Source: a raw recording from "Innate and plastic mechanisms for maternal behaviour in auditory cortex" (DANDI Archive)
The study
Mouse pups away from the nest emit ultrasonic distress calls, and virgin females can learn to retrieve them while co-housed with a mother and litter. The authors imaged calcium in excitatory or inhibitory neurons of female auditory cortex during tones, pup calls and tempo-morphed calls, asking how much of the sensitivity to calls is innate and how experience and oxytocin shape it.

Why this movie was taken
It is one of many recordings, not chosen for what it shows, and may be uneventful. It shows left auditory cortex in vivo of mouse EV38 (C57BL/6), a pup-experienced, co-housed virgin female. Two-photon imaging of a calcium indicator (type not recorded) in excitatory neurons; a cell brightens as calcium rises with firing. The session label lists calls j1a and j3a (non-prototypical) and j8a (prototypical, with the most common interval between syllables); sound times are not stored. One grey panel, 59.14 s, 232 frames about 0.26 s apart, from raw frames 938-1171 of 1220. A 3-frame (0.8 s) running mean and slight smoothing blur fast changes; contrast is fixed, gamma 0.7. Motion and bleaching are uncorrected; scale is not recorded; the view may be rotated or mirrored.

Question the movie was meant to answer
Which excitatory neurons change in brightness while pup calls are played, when, and how does this vary between cells?

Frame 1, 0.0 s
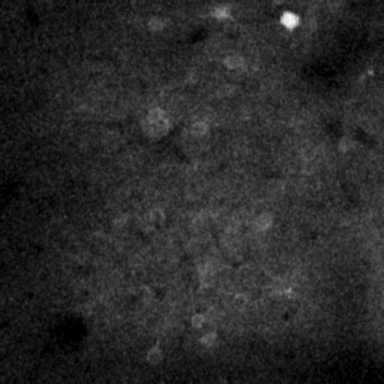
The excitatory neurons of this mouse's left auditory cortex sit in a dense felt of axons and dendrites, and most appear to be near their resting calcium level. Their somata are faint, several of them rings around a darker centre, as expected when the indicator fills the cytoplasm but stays out of the nucleus. The haze between them is neuropil, and the dark patches are probably blood vessels, which carry no indicator.

When such a neuron fires, voltage-gated channels admit calcium, the indicator brightens within a fraction of a second, and the signal decays more slowly as calcium is pumped out. Sound reaches these cells through the thalamus and local recurrent connections, while inhibitory neurons, unlabelled here, restrain them. In other work on auditory cortex, only a sparse subset responds to any one sound. The experiment asks which cells respond to pup calls of typical and altered tempo in a female that has lived with pups.

One compact soma far outshines the rest and looks filled, without a dark nucleus. It could be firing, but one frame cannot separate that from heavy indicator expression or an unhealthy cell with chronically high calcium. Whether it fades will help decide.

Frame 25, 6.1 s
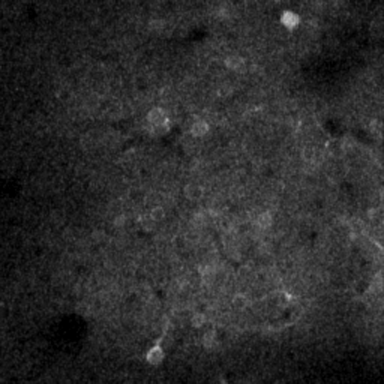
Two excitatory neurons have probably fired within a second or so of each other. The soma near the lower edge is barely visible at about 3 s, starts to brighten just before 4 s and is clearly brighter by 5-6 s, with its nucleus still dark and the process leaving it, probably a dendrite, bright too. Calcium rising in both is what spikes spreading back into a dendrite would produce. Its closest neighbours do not brighten with it, so the activity is selective; without sound times, it could be call-driven or spontaneous.

The very bright soma loses about 60% of its signal by 4.6 s, nearly doubles again by 5.4 s and then resumes its fall. A fast rise and slow decline are the signature of spiking followed by calcium clearance, so constant heavy expression or chronic overload alone cannot explain its brightness. The star-shaped cell fades over the same seconds, probably also clearing calcium.

The neuropil brightens by about 7% near 4 s and again around 6 s, as thin curved neurites begin to appear. Inactive somata and vessels keep their place and look, so shared activity in axons and dendrites is likelier than a focus change.

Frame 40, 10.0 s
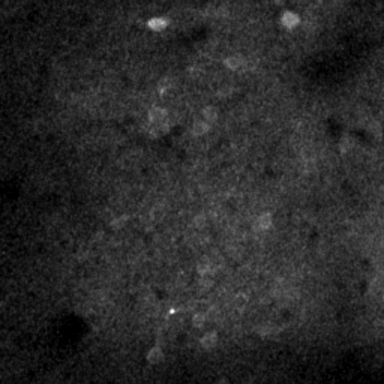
The lower neuron fires once more before its burst ends, this time during a brief event across the tissue. Its soma and dendrite reach a second peak at about 6.7 s, then lose half their signal in some 1.5 s, as expected when spiking stops and pumps clear calcium.

Around 6.4-6.9 s several neurites light up together, including a long, thin, curved one near that neuron, while the neuropil brightens by about 11%; most are gone by 8.2 s. Because somata and vessels hold their positions and look meanwhile, calcium transients in many axons or dendrites are the likely cause. Whether the long fibre belongs to the lower neuron is unclear.

Activity then appears elsewhere. A small soma touching one of the upper cells brightens at 8.7-9.2 s and fades by 10 s, while a soma near the upper edge, invisible at 9.2 s, is among the brightest at 10 s, probably firing strongly. A bright point near the lower neuron's dendrite could be a local calcium signal in a spine, bouton or crossing fibre. Some activity is thus shared and some confined to single cells; a link to calls cannot be tested here.

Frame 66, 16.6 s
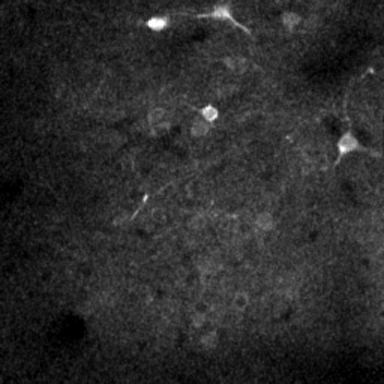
Several excitatory neurons now fire almost together. Between 15.6 and 16.6 s calcium rises sharply in a star-shaped neuron at the upper edge, the compact upper-edge soma that lit up at 10 s, one member of the touching upper pair and a neuron beside the vessels. Signal fills several somata and proximal dendrites, as spiking that spreads back into dendrites would produce, and the neuropil brightens by about 6%. The paired cell's touching neighbour stays dim and the vessels hold still, so focus shift is a poor explanation. Shared thalamic or recurrent input, perhaps evoked by a call, or a spontaneous network event could recruit such a subset.

The compact upper-edge soma had reached the display ceiling at about 11 s and lost almost four-fifths of its signal by 15.4 s, so this is a second, separate transient. Across from it, the soma that outshone the rest at 0 s rises a little near 10 s and then only dims slowly.

A weaker episode came at 11 s, when neurites, a different branched cell and, faintly, the star-shaped neuron lit up, then mostly faded by 13.3 s. The large upper soma proves to be two touching cells: one brightens as a ring near 12.8 and 15 s while the other does not. The lower neuron has gone quiet.

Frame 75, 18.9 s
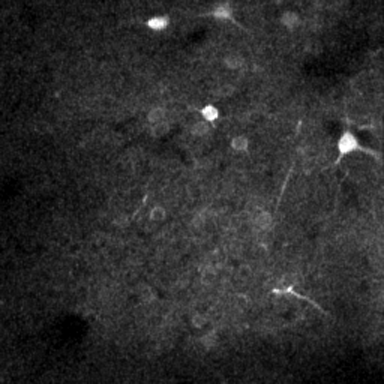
A second burst of activity follows the first by about two seconds, recruiting an overlapping but different set of excitatory neurons. After 16.9 s the paired cell loses calcium until about 18 s, then brightens abruptly by 18.9 s, and the neuron beside the vessels, which had dimmed only slightly, rises above its earlier peak. This looks like renewed spiking on top of incompletely cleared calcium. The star-shaped neuron instead fades from about 18 s, so it joined only the first burst.

New participants include a small soma below the pair, faint at 18.4 s and clear at 18.9 s, and a long, straight neurite. A branched process lower in the tissue starts earlier, near 17.9 s, and keeps brightening; it is probably a dendrite whose soma lies outside the plane. These two also lit together near 11 s, so they may belong to one hidden neuron or to cells that fire together. The neuropil brightens by about 10% at the same moment, while the paired cell's touching neighbour and the vessels stay unchanged, so calcium rather than focus probably reveals the thin fibres. Repeated calls or recurrent network activity could produce such bursts.

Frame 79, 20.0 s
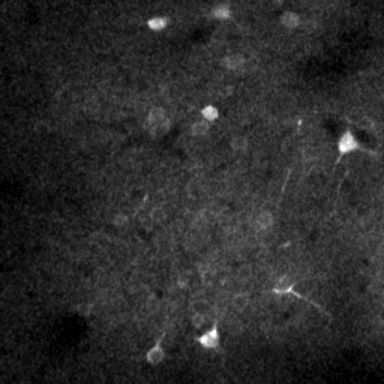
Activity now passes to two excitatory neurons near the lower edge as the second burst winds down. The triangular, pyramidal-looking cell is barely visible at 18.9 s, brightens through 19.2-19.5 s and levels off by 19.7-20.0 s, its soma and short upward dendrite filled with calcium. The neighbour beyond it emerges over the same second, with a dark nucleus and a bright process; it is probably the lower neuron that fired at 5-6 s, now active again. The small ringed soma touching the triangular cell stays dim, so recruitment is selective. Their delayed onset suggests recurrent relay or later sound input, but neither can be tested here.

Meanwhile the paired cell and the neuron beside the vessels dim gradually, while the small soma below the pair nearly disappears. The vessel-side neuron's dendrites fade more than its soma, probably because thin processes clear calcium faster.

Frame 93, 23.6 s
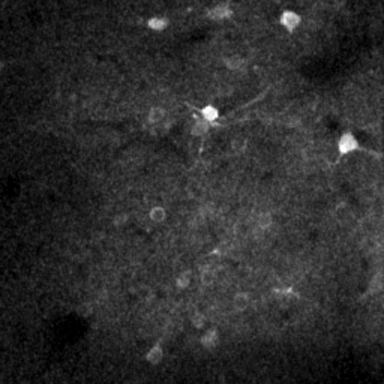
A third burst of activity begins just after a smaller event at about 22 s. From 20.0 to about 21.8 s the paired cell and the triangular lower neuron lose calcium, as expected when spiking stops and pumps catch up. Meanwhile the lower neuron fires again, peaking near 22.3 s above its 20 s level. A soma at the tissue's edge lights within about 0.8 s and then decays, and the straight neurite and lower branched process return with it as the neuropil brightens by about 9%. These fast rises and slower falls among unchanged inactive cells point to calcium rather than focus.

From 22.5 s both compact upper-edge somata brighten together, peaking near 23.3 s. The paired cell follows after 23.0 s and by 23.6 s is at its brightest of this interval, with several dendrites lit, probably by a spike burst spreading back into them. Its touching neighbour rises only slightly, perhaps from spilled light. A small ringed soma farther down emerges over the same second, and the vessel-side neuron brightens modestly, while the triangular cell stays dim. Staggered onsets fit recurrent recruitment or successive syllables, but neither can be tested here.

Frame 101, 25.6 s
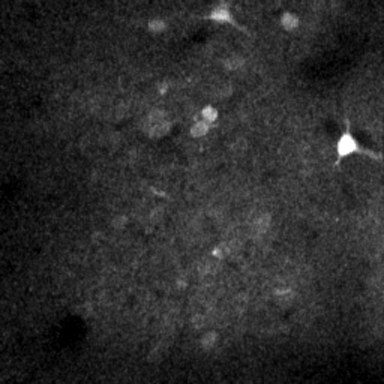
The third burst reaches its height near 24.1 s, when fine neurites light up across the tissue and the neuropil brightens by about 15%, the largest shared rise so far. So broad an event fits a common input, such as a call, or a spontaneous network event; brief spontaneous body and whisker twitches also engage auditory cortex in other mice (PMC13326863).

The neuron beside the vessels fires strongly. Its soma brightens steeply between 23.8 and 24.3 s and stays near the top of the display range to 25.6 s, so a plateau cannot be told from a slow decay. Its upward and downward dendrites light with the soma, as expected if a spike burst spreads back into them; their thinnest parts fade by 25.3 s. A process-bearing soma above the large pair peaks near 24.6 s, and the star-shaped neuron rejoins, growing brighter from 24.3 s to 25.6 s.

The previously leading paired cell and the two compact upper-edge somata dim as spiking slows. The paired cell's neighbour brightens modestly to 25.6 s while that cell is already fading, so spilled light does not explain it and it probably fires weakly. One of the two cells within the large upper soma brightens with it.

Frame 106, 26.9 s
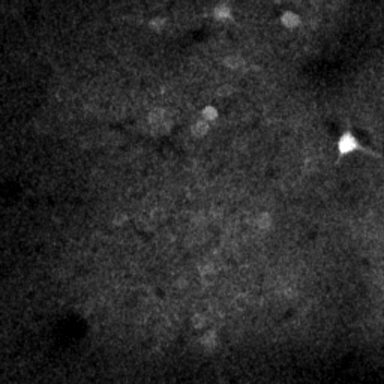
The third burst is winding down, with no clear new firing to replace it. The star-shaped neuron at the upper edge loses calcium steadily from about 25.9 s, and its processes nearly vanish by 26.9 s, as expected when spiking slows and pumps clear calcium. The vessel-side neuron's dendrites fade too, while its soma stays near the top of the display range. That fits slower clearance from the larger cell body, though continued spiking cannot be excluded.

The small structures quieten as well. Two short neurites and a bright point in the lower tissue disappear by about 26.4 s, and the neuropil falls back to its resting level, so shared drive to the axons and dendrites has probably ended. The weaker member of the touching pair loses signal and again looks like a ring around a dark nucleus, as a cell with cytoplasmic indicator does near rest. The tissue slides sideways very slightly near 26 s, but inactive somata and vessels keep their look, so most of the fading is probably falling calcium rather than a change of plane.

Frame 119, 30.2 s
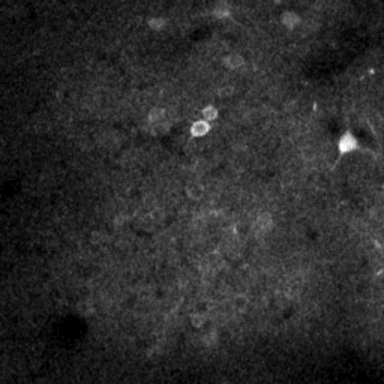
After a lull of about three seconds, one excitatory neuron of the touching pair fires. It is the dimmer member at 26.9 s, and it stays dim through 29.7 s. By 30.2 s its cytoplasm is a bright ring around a dark nucleus, as expected when a spike burst lets calcium into a soma whose nucleus holds little indicator. Its partner, which had lost calcium until about 28.7 s, begins a smaller rise at the same time. Touching cells can thus start together but to different degrees, whether driven by a call or spontaneously.

The vessel-side neuron has dropped below the display ceiling by about 28.9 s, so calcium clearance is now outpacing any remaining spiking, though its soma stays bright.

Short neurite segments appear near 28.7 s, are strongest at 29.2 s and then mostly fade. They are scattered but rise and fall together, while inactive somata and vessels do not change, so they are probably branches of one active neuron, mostly outside the plane, or of a few cells firing together.

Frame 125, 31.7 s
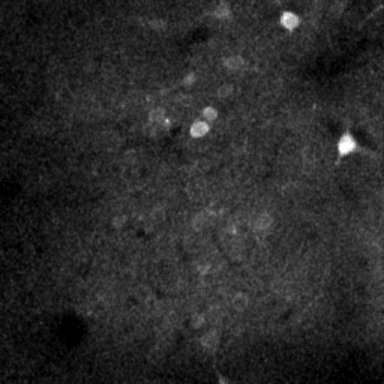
A fourth burst of activity develops around the touching pair. The leading cell's calcium climbs until about 30.7 s, then falls, and its partner roughly triples from its 29 s level to a lower peak at the same moment. A compact soma at the upper edge, faint through 30.5 s, brightens sharply from 30.7 s and stays bright to 31.7 s around a dimmer nucleus, suggesting a strong spike burst followed by slow clearance. The vessel-side neuron also brightens again by 30.7-31.0 s, probably through renewed spiking on top of calcium left from the third burst. The star-shaped neuron joins only weakly and briefly, so each burst recruits a different mix, perhaps through shared input or recurrent excitation. The neuropil brightens by about 11% as these cells start.

The leading paired cell changes from ringed to more evenly filled because its centre brightens later and fades more slowly than its rim. A lag of nuclear behind cytoplasmic calcium could do this, as reported in cultured hippocampal neurons (PMC9795003). A small soma above the pair rises from about 30.7 s to a peak near 31.5 s and is probably active too.

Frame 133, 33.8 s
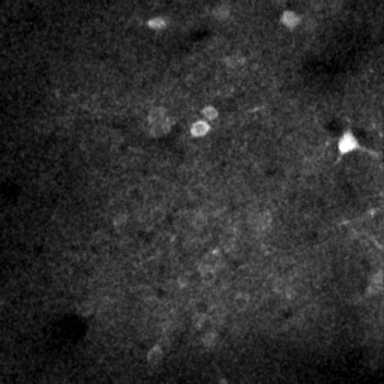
The fourth burst passes to another excitatory neuron at the upper edge as the compact one fades. The newcomer, across the dark vessel-like patch from that cell, is faint at 32.0 s, clear by 32.5 s, brightest near 33.0 s and slightly dimmer by 33.8 s. This is the time course expected if a short spike burst raises calcium and pumps then begin to clear it.

In the touching pair, the more active cell loses calcium until about 33.0 s, then brightens to 33.8 s. Its cytoplasm rises first, giving a ring around the nucleus as at its 30 s onset, while its partner changes little, so renewed spiking is likely. The vessel-side neuron stays at the display ceiling, which hides any new firing.

From about 33.3 s branched neurites and a soma at the tissue's edge light up together, the lower neuron begins to recover, and the neuropil brightens by about 10%. The same edge soma rose quickly and decayed slowly at 22 s. With inactive cells unchanged, this is probably another shared calcium event rather than a focus shift.

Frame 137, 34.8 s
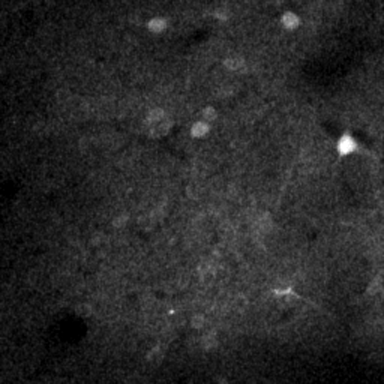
The fourth burst fades in its main participants while a few lower structures become active. The more active cell of the touching pair dims within about half a second and then changes little, probably because spiking slows and pumps lower calcium; its partner and the two bright upper-edge somata fade more modestly. The vessel-side neuron's soma stays at the display ceiling, so its own decay cannot be judged. The lower neuron, faint at 33 s, reaches a small peak at 34.0 s.

The paired cell loses its ring because its rim falls faster than its centre, which fits nuclear calcium lagging the cytoplasm. The neurites at the tissue's edge fade quickly and the edge soma slowly, while the branched process lower down rises from about 33.8 s to a peak near 34.6 s, followed by a thin, straight fibre and a bright point. The branched process and straight fibre lit together at 11, 19 and 22 s, so they are probably firing again. The tissue does shift briefly near 34.3 s, so part of these changes may be optical.

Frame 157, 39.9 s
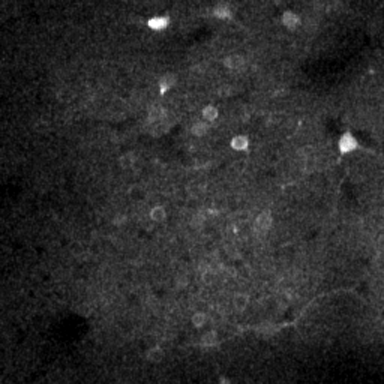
A small event near 36 s precedes the fifth burst. The active member of the touching pair brightens again by 36.1 s, the lower neuron peaks with its process lit at about 36.6 s, and a mid-tissue soma follows at 37.1 s, so these cells do not act quite alone; the neuropil rises by about 5%.

The fifth burst then spreads in steps. One compact upper-edge soma fades almost to background by 37.4 s, then climbs through 38.1 s to the display ceiling by 39.2 s, as strong renewed spiking would produce; the other keeps dimming. The star-shaped neuron rises alongside it, its processes lit by 38.7 s and fading by 39.9 s, and so does a partly visible structure at the lower edge. The vessel-side neuron, having cleared some calcium, also brightens modestly.

A second group joins by 39.9 s: a ringed soma just beyond the touching pair, a soma with a bright process above it, and the pair's previously dimmer member, while its partner stays low. This swap supports separate recruitment, by successive sounds or recurrent excitation. Two small rings, fine neurites and the long curved fibre lit at 6.7 s brighten in the same second, probably with the burst.

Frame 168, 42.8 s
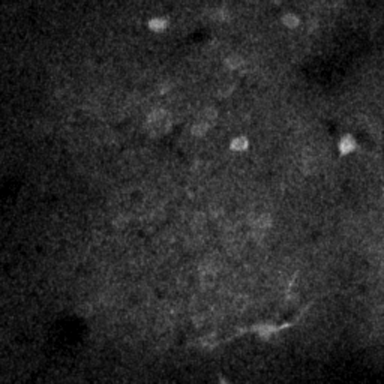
The fifth burst is ending as calcium clears from most of the neurons it recruited. The ringed soma beyond the touching pair still brightens until about 40.5 s, then fades over some two seconds. The compact upper-edge soma leaves the display ceiling and dims steadily to 42.8 s, while the soma with the bright process nearly disappears. The vessel-side neuron declines less, so it probably clears calcium slowly or keeps some spiking.

Near the lower edge, a smaller event follows at about 42 s. The long curved fibre appears continuous with a spindle-shaped swelling, probably a soma with dendrites extending from both ends. Having weakened by 41.0 s, swelling and fibres brighten together to a peak near 42.5 s, while a lower-edge structure and a bright point flash near 41.7 s. The swelling outlasts its thin fibres, as a cell body would, so one neuron probably fired.

The thin process below the vessel-side neuron, clearest at 40.5-41.0 s, brightens without a matching somatic rise. It also lit at 6.7 s, when that soma was silent, so it probably belongs to another cell.

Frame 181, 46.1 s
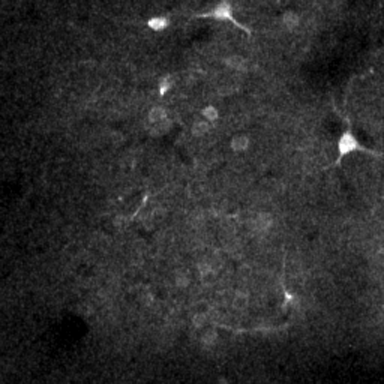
A sixth burst begins, led by one excitatory neuron and joined by others about 1.5 seconds later. The star-shaped neuron, barely visible at 43.8 s, lights its soma and dendrites by 44.5 s and stays bright to 46.1 s, suggesting repeated spikes or slow clearance. Its upper-edge neighbour recovers from about 45.1 s and approaches the display ceiling by 46.1 s. The vessel-side neuron, after partial clearance, jumps over the last half second with its dendrites lit, as expected if spikes spread back into them. One member of the touching pair rises while its partner, after a small rise near 45.1 s, falls back; the ringed soma beyond them continues clearing calcium from the fifth burst. This lag fits recurrent recruitment or successive sounds.

From 45.6 s the process-bearing soma above the large one and a small cell near the lower edge brighten steeply, the latter with processes running upward and along the lower tissue. Fine neurites light elsewhere and the neuropil brightens, while inactive somata keep their look, so these newcomers are probably firing with the burst. The small cell's process now crosses the place of the fading spindle-shaped swelling.

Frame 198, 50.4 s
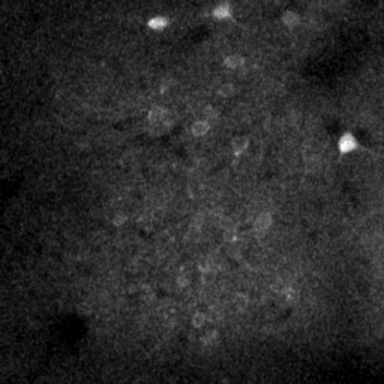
The sixth burst gains one late participant, subsides, and is followed by a brief shared event near 49.7 s. The ringed soma beyond the touching pair brightens from 46.1 to about 47.4 s, when the pair's active member is already losing calcium, then fades by 49.7 s. It also peaked late in the fifth burst, so it may receive later recurrent drive or prefer a later part of a sound; two bursts cannot settle this.

The star-shaped and vessel-side neurons lose signal from their dendrites before their somata, consistent with spiking easing and thin processes clearing calcium faster. The vessel-side soma leaves the display ceiling only near 50.4 s. The small lower cell halves its signal in about a second, its process and the curved fibre vanishing by 48 s, and the separate branched process rises briefly at 48.6 s.

The compact upper-edge soma dims until about 48.1 s but is bright again at 49.7 s, suggesting renewed firing. Many bright points and short neurites light at that time and the neuropil brightens by about 12%, so this firing is part of a wider event. The pair's quiet member rises only slightly, too little to call active.

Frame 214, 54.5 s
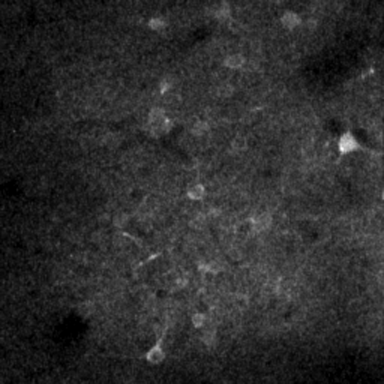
Activity shifts to small, scattered excitatory neurons as those from the sixth burst clear calcium. The two bright upper-edge somata dim steadily, probably with little new spiking. The large upper soma is two touching cells, and one of them brightens alone as a ring, peaking near 51.2 s. The process-bearing soma above them follows, brightening from 51.5 s, peaking near 52.5 s and fading over the next two seconds, as a short spike burst would produce. A small ringed lower soma rises over the same second, rises again near 53.8 s and then fades, consistent with two brief bursts.

Scattered neurite segments light together near 53.1 s, in nearly the same set as at 29.2 s. A recurring set suggests branches of one neuron outside the plane, or cells that fire together, rather than random drift.

By 54.5 s, a ringed soma in mid-tissue and a lower-edge neuron with its dendrite have appeared. The neuropil is about 13% brighter at that moment and other neurites light too, so calcium is probably rising in both during a shared event. The vessel-side soma partly declines, then brightens slightly at 54.5 s, too little to establish renewed firing. Whether calls recruited any of these cells cannot be tested here.

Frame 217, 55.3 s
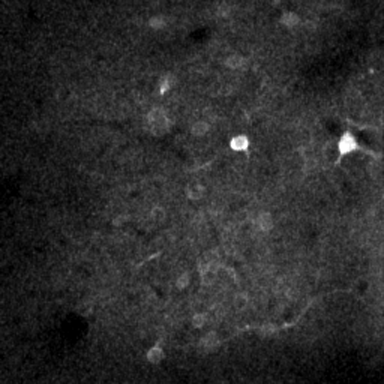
A compact excitatory neuron between the large soma and the vessel-side neuron fires strongly, probably opening a seventh burst. Its soma is a barely visible ring at 54.5 s, clear by 54.8 s and close to the display ceiling by 55.3 s, with its nucleus still dimmer and a short dendrite lit. A spike burst spreading back into that dendrite would produce this; frame averaging may stretch an even sharper onset. It occupies the place of the ringed soma beyond the touching pair that peaked late in the fifth and sixth bursts, so the same cell now leads.

The vessel-side neuron brightens in step, its upward and downward dendrites emerging by 55.3 s, so the slight rise at 54.5 s that I left open was probably the start of renewed firing. The process-bearing soma also recovers modestly. Shared input could recruit all three, but call timing is unknown.

Meanwhile the mid-tissue ring and lower-edge neuron dim within about half a second of their peak near 54.8 s, as after a brief burst, while the long curved fibre reappears and another neurite vanishes. A small tissue shift cannot be excluded, but would not easily explain such unequal changes.

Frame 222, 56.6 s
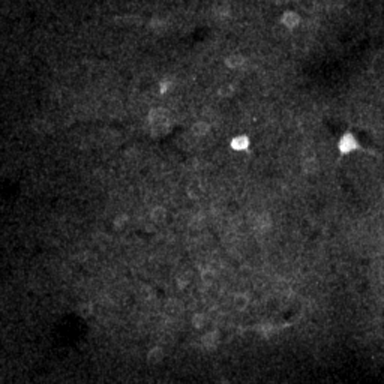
The seventh burst peaks and begins to subside. The compact neuron's calcium rises further until about 55.6-55.8 s, when its soma saturates the display, hiding the dimmer nucleus, and thin dendrites appear below it and to one side. The vessel-side neuron peaks at about the same time, with its dendrites lit. By 56.6 s both cells have lost most of their dendritic signal while their somata stay near the display ceiling, as expected when spiking eases and thin processes clear calcium before the cell body. The process-bearing soma also dims from about 56.1 s.

The spindle-shaped swelling and its fibres brighten together at 55.6-56.1 s, then fade, the far curve first. Because this repeats their joint rise near 42 s, it supports a single neuron that took part in the burst.

The initially bright upper-edge soma recovers slightly by 56.3 s, which could be a small calcium rise. Other faint rings look clearer as the fine neurites fade, without a clear rise of their own, so I would not call them active. The tissue may shift briefly near 55.6 s, so a little of the dendritic fading could be optical.

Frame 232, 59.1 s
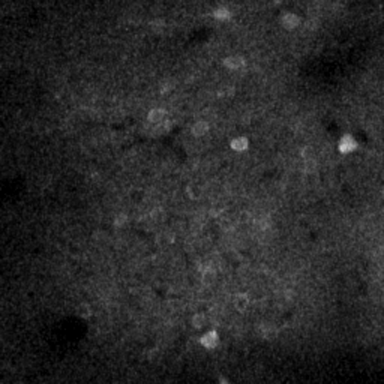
The seventh burst hands over to two widely separated excitatory neurons while its first participants clear calcium. The triangular lower neuron, faint at 56.6 s, brightens through 57.1-57.3 s and peaks near 57.9 s with short dendrites lit, then loses much of its signal by 59.1 s. The small ringed soma touching it again stays dim, as at 20 s. A process-bearing neuron at the upper edge, probably the star-shaped one, follows nearly the same course, its thin process visible only near the peak. Such brief rises fit short spike bursts, and their shared timing suggests common or recurrent input. A structure at the tissue's lower edge also appears by 57.9 s, but too little of it shows to identify.

The compact neuron leaves the display ceiling and dims steadily over about two seconds, its darker nucleus visible again. The vessel-side neuron declines more slowly, as after earlier bursts, supporting slower clearance or residual spiking. The recording ends with these cells still above rest; whether pup calls drove any burst remains untested.

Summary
Excitatory neurons of auditory cortex receive sound through thalamus and local connections. Spikes admit calcium within a fraction of a second, and clearance takes seconds. Here a sparse, changing subset fired in loose bursts above mostly quiet neighbours. A few cells were active early (4-6 s and 10 s). Shared bursts began near 16, 18.9, 23, 30, 38, 44.5 and 55 s, with smaller events near 22, 36, 42 and 49.7 s; burst boundaries are my judgement and some run together.

The star-shaped neuron joined several bursts but skipped others. The vessel-side neuron, faint at 0 s, joined most from 16 s on and stayed bright to the end. The soma that was brightest at 0 s had lost 60% of its signal by 4.6 s and fired again at 5.4, 23.3 and 31.2 s, so constant heavy expression or chronic calcium overload is unlikely. Processes often lit with somata and faded first. Many thin neurites and small rings also lit in groups, probably with calcium, because inactive cells kept their look; small focus shifts may have contributed briefly, as near 34 and 55.6 s.

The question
The movie answers this partly. It shows which neurons brightened and when: an upper-edge soma and the vessel-side, triangular and upper paired cells at 20.0 s; the lower paired cell and the initially bright soma at 31.7 s; the star-shaped neuron, its upper-edge neighbour and the vessel-side neuron at 46.1 s; and the compact neuron near 55.5 s, still fading at 59.1 s. Cells differed in how often they fired, their onset and their decay, while many barely changed. The movie cannot show that calls caused any rise or that j8a differed from j1a or j3a, because sound times are absent. Averaging, display saturation and slight tissue jitter also limit amplitudes and onset times.

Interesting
1. Touching neurons were recruited differently. The upper paired cell led at 16.6-23.6 s with the lower nearly flat; at 30.7 s both fired, the lower more strongly; the lower fired almost alone at 33.8 and 36.1 s, and the upper at 40.2 and 46.3 s. This could mean different inputs or tuning. I am fairly confident of the difference, but not of its cause. Traces aligned to calls and tones would test it.

2. The vessel-side neuron stayed bright for seconds after its dendrites dimmed. When unsaturated, its signal halved in about 3 s, as in the initially bright soma, against about 1.5 s in the compact and lower paired cells. It may clear calcium slowly, hold more indicator or keep spiking. I am confident of the persistence, less so of its cause. Cell-attached recording during imaging would separate these.

3. The neuropil brightened by about 4-16% in some fifteen brief events, most strongly near 24.1 s, as groups of neurites and somata lit up. Burst order still varied: the compact cell was late at 40.4 and 47.4 s but led at 55 s. Calls are one possible drive; spontaneous network activity or body twitches, which engage auditory cortex in other mice (PMC13326863), are others. I am confident of the shared events, not of their source. Sound and movement records would test it.

